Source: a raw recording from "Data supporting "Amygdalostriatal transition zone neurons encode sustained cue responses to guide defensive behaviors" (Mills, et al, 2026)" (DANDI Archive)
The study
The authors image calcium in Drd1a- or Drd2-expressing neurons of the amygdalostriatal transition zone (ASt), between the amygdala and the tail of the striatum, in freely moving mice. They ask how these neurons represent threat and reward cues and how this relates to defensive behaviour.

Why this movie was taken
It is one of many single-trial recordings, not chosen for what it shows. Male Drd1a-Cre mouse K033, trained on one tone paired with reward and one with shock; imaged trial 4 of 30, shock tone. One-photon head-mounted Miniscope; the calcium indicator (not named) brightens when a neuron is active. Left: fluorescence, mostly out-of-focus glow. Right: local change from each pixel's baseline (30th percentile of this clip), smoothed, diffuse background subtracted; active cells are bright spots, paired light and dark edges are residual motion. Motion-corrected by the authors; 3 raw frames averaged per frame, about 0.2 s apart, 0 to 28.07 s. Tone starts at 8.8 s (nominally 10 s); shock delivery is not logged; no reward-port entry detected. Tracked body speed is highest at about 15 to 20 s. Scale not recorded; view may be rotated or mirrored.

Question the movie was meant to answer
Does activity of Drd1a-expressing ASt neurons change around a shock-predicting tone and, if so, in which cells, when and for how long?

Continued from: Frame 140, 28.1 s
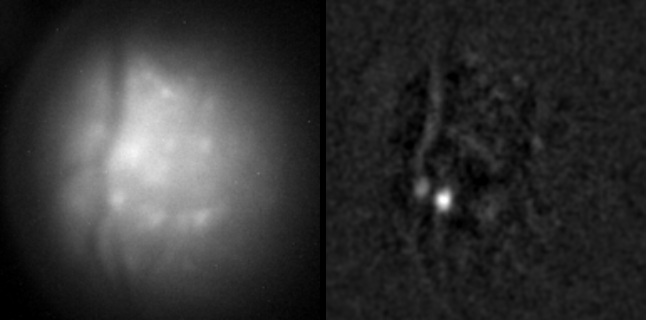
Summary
Drd1a neurons of the ASt are, from work in neighbouring striatum, probably quiet until convergent excitatory input makes them spike. Calcium then enters quickly and is cleared over seconds, which the indicator reports. Before the tone, single cells burst asynchronously; two somata rose together at 1.6 to 1.8 s, another burst at 5.9 s, and a focus beside the vessel brightened by 8.5 s. At tone onset (8.8 s) the field-wide glow rose by about 3% within one frame and decayed over about 3 s, and one soma jumped with it. The cell of 5.9 s burst again at 9.9 to 10.1 s. Individual cells accumulated from about 12 to 18 s, the first of them before running began. At 18.6 s the glow jumped by about 11% and at least six resolved somata rose in the same frame. They peaked within about 0.2 s, one neighbour later, and cleared over roughly 1 to 5 s. A cell beside the vessel burst at 26.1 s, followed by a repeat burst of the vessel-edge cell at 26.9 s. Small tissue shifts distort some weaker signals, especially along the vessel.

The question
Yes, with limits. Activity changes at two moments tied to the trial. At tone onset a small, brief, field-wide rise appears while the mouse is nearly still, and one resolved cell joins it; in threat-conditioned mice, tail-striatal direct-pathway cells also peak in the first 2 s of the tone [PMC12139847]. About 9.8 s after onset a much larger volley involves many cells and lasts about 3 s in the glow. Two of the dataset's other shock-tone recordings from trained mice show a similar jump 9.7 to 9.9 s after onset, whereas two unpaired recordings do not, even during fast running in one. That favours shock, or its expected time, over running alone, but shock is not logged and a dash coincides. A clear onset step was not seen in those two other shock-tone trials, so it needs repeats. Most bursts between and after these moments resemble the pre-tone background. Steadily active cells would be hidden by the baseline, and decreases are hard to judge.

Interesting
1. The late volley (18.6 s) drives one soma far harder than its neighbours. It peaks at 18.8 s and decays smoothly until about 23 s, with a time constant near 1.6 s, so one dense burst suffices. I am confident of a shared calcium event, less so of its cause. Footshock excites a subset of nearby ventral tail-striatal Drd1a cells, and movement onset another [PMC9897731]. Test: log shocks, and compare delivered with omitted shock and movement-matched periods.

2. The tone-onset rise (8.9 s) is brief and uneven across the field. It could be an auditory or learned threat signal, or follow a small head movement or startle. Confidence is moderate. Test: average across trials, add head acceleration and a calcium-insensitive reference channel, and compare with unpaired tones.

3. The same cells fire repeatedly outside the cue: one at 5.9 and 10.1 s, the vessel-edge cell at 1.6 and 26.9 s. A burst during the tone is therefore weak evidence of cue coding in that cell. Test: track each cell's event rate across trials and tone-free periods. The vessel's darkening around the volley needs no dilation, since its dark band shifts slightly but does not widen.

